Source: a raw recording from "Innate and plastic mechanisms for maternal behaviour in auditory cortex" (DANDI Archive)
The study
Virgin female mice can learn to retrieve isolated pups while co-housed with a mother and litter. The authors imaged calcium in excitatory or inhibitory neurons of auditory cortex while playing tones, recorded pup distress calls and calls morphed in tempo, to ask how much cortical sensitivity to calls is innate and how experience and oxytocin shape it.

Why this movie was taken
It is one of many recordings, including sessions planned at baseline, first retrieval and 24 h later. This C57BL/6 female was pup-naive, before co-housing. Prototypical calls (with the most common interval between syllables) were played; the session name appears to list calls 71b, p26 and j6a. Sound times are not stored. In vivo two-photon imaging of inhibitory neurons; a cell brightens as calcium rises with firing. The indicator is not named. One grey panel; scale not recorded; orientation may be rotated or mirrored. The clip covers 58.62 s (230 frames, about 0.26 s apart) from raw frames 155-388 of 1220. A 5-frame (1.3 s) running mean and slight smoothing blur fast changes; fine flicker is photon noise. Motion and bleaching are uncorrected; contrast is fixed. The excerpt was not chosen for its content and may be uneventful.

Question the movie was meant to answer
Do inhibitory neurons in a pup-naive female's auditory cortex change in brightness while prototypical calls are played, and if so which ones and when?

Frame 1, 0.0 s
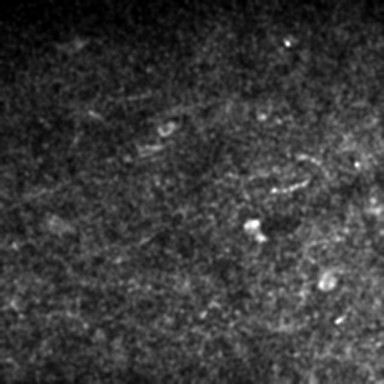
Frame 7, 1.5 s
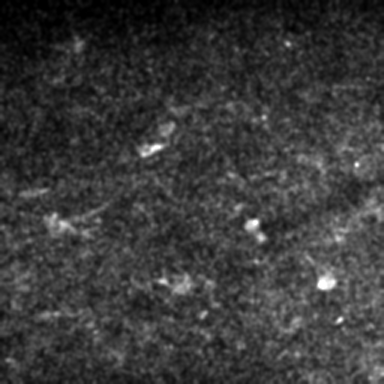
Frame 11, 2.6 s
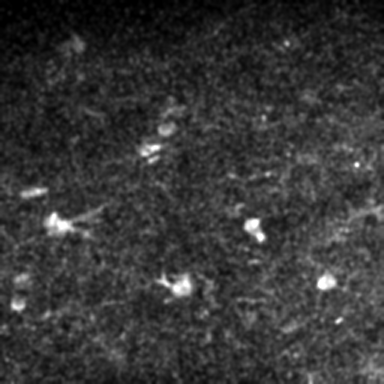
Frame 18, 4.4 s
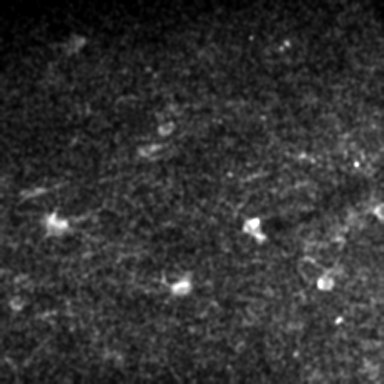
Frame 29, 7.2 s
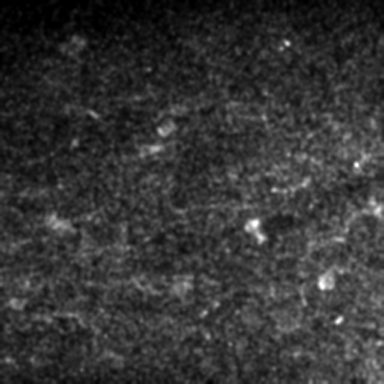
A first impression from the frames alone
Fine neurites tend to be visible when the soma group is quiet, and to fade when it is active. Frames: the straight beaded neurite is bright at 0 s, fades just before the first somatic event, returns at 7-10 s, and is faint during the second event. It reappears near 20 and 32 s, is almost absent at 36-45 s during the third event, and returns by 51-55 s. By eye the surrounding neuropil also looks dimmer at 3-5 s and 40-45 s. The relation is imperfect: the curved neurite is visible at 13-15 s. Inference: either two inhibitory populations alternate, for example by mutual inhibition or with brain state, or a small axial shift with state hides thin processes and modestly alters somata. Both readings matter, because the second would place a focus artefact under the main events.

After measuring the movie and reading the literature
Some fine processes dim during cell events
In one minute of film, two of six measured thin processes were dimmer during all three bursts of activity in two nerve cell bodies, but others were not, the link vanished between bursts, and similar mixtures appear in other movies, so chance overlap is the likeliest reading.

The tests that would settle this could not be run: no pupil, running, sound times, z-stack or cell identity, and only 234 of 1220 raw frames. The between-event test that could be run came out against a general alternation.

What is seen is narrower than the first reader's claim. The straight beaded and curved neurites, 2 of 6 measured processes, are dimmer than both flanking quiet windows in 3 of 3 events of the branched and central somata. The second-row neurite, also named, is dimmer in 0 of 3, and all processes together in 11 of 18 process-events, with about 6 expected. The beaded neurite drops to half its usual contrast and correlates at -0.53, the only process of six that survives correction. Leaving out either large event keeps it at -0.40 or lower. Upper-right neuropil dips in 3 of 3 events, about a second behind the somata; left neuropil correlates little.

Between events the relation is absent (-0.02 for the beaded neurite). The beaded neurite halved before the first somatic rise, was dim before event 3 and stayed dim after it. That order argues against the somata silencing it, although the 1.3 s running mean blurs fine timing. Processes flicker at different times and most pairs share little.

Five other movies show positive coupling between groups of active somata and thin spots. That contrast is less telling than it looks, because the group measure hardly detects the effect here either. Taken soma by soma, 4 of the 5 hold a cell with 7-11% clearly negative spots, against 11-12% here. Such mixtures seem ordinary. Only the link with neuropil is more extreme here: the two cells are the lowest of 79.

A focus shift is not shown. Static gain and structural correlation stay inside or at the edge of the quiet range. But event 3 holds the lowest structural correlation, one punctum dims in both large events, another brightens in event 1, and four supposedly stable somata brighten in event 1. Puncta are partly clipped and nothing is calibrated for depth, so I keep 15% for it.

I commit to a largely chance overlap of separate process activity and field-wide neuropil with three somatic events (about 60%). State or sound acting oppositely on inhibitory subsets is the chief rival (20%), and would be a new case of what Bugeon and colleagues report for identified types. The source paper was not readable; its record does not mention the pattern. The cause remains untested.

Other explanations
1. Brain state or sound raises one inhibitory set while other processes and neuropil fall (about 20%, inferred). Needs pupil, running or sound times: cannot be run. For: five somata rise together in event 1; the neuropil dip trails by about 1 s. Against: no quiet-period relation; second row 0 of 3; left neuropil weak; not seen at group level in 5 movies.

2. Direct mutual inhibition (about 5%). Needs cell identity and the fade to follow the rise. Identity cannot be tested; the timing came out against it for beaded in event 1 and before event 3.

3. Axial shift as main cause (about 15%). The needed test, a calibrated z reference, cannot be run: no stack or red channel. Indirect checks are mixed.
Against a shift: static gain 1.01 and 0.97, within the quiet range 0.92-1.05, and the lowest (0.92 near 10 s) occurs with bright neurites; structural correlation 0.90 and 0.88-0.89 against 0.88-0.91; the difference map shows isolated somata and diffuse dimming.
For a shift: event 3 contains the lowest structural correlation, 0.879. Punctum P1 falls in both large events (492 and 478 against 572 raw, frame SD 86), and P2 rises in event 1 (751 against 686; SD 63); P3 is steady. Four supposedly stable somata brighten in event 1: upper ring 198 v 182, pair 372 v 267, right 343 v 304, top left 136 v 105; activity or focus could do this. Puncta are partly clipped, so they are poor focus markers. The 19.5-21.5 s puncta change shows only that lateral movement is detectable.

4. Bleaching or laser drift: detrending strengthens beaded (-0.41 to -0.53), so not the cause.

5. Processing or excerpting: see tried_and_rejected. Excerpting is a live route to chance.

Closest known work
Nearest: PMC9279161 (opened by passages; Bugeon 2022). Same: inhibitory subtypes in vivo favour opposite brain states, with negative spontaneous correlations between types at opposite ends of one axis. Differs: identified somata in visual cortex. Left as new: only that 2 of 6 unidentified processes and nearby neuropil dim during three events in one auditory-cortex field.

PMC5519560 (opened by passages). Same: neuropil coherent across the field and only partly coupled to somata. Differs: the passages read report positive, weaker cell-neuropil correlations, in visual cortex.

PMC3540901 (opened by passages; Alitto and Dan 2013). Same: VIP and layer 1 cells rise while excitatory and some PV cells are suppressed. Differs: stimulated basal forebrain, somata, visual cortex.

PMC6226614 (opened by passages; Abs 2018). Same: awake auditory cortex, layer 1 NDNF cells inhibited by SST cells. Differs: no such spontaneous alternation in the passages read.

PMC7318612 (opened by passages). Same: axial shifts of microns change bouton brightness far more than larger bodies. Differs: has a calibrated z reference.

PMC11424404 (opened by passages): VIP cells and state; no neurite alternation in the passages read.

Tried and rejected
- 'All fine neurites fade': second row 0 of 3 events, (240,205) 1 of 3.
- Absence from other movies as clear evidence: rejected; group level differs, but single-soma shares of negative spots are similar in 4 of 5.
- Focus as sole cause: gain and structure not distinctive, but puncta and ring cells are mixed and uncalibrated.
- Bleaching: detrending strengthens the effect.
- Regular neuropil rhythm: autocorrelation peaks at most 0.19 at lags of 6 s and longer; peak spacing 2.6-7.4 s.
- One neuropil mode explaining everything: event maps correlate only -0.23 to -0.50 with the quiet neuropil map.
- Processing: the movie is a single plane, no projection is stated. The 1.3 s running mean and 1.1 px smoothing widen and slow signals and inflate apparent correlation; the surrogates keep that smoothness, yet sub-1.3 s order is uncertain. Fixed contrast clips bright bodies but not the neurites. Neither would make opposite signs.
- Excerpt: 234 of 1220 raw frames with three events; a chance alternation in this minute cannot be excluded. The other raw frames, z-stack, pupil and sound times were unavailable.
- Same-field depth scale from the two other NV28 movies: correlation 0.79 after a 5 px shift, different sessions, so not usable as a calibration.

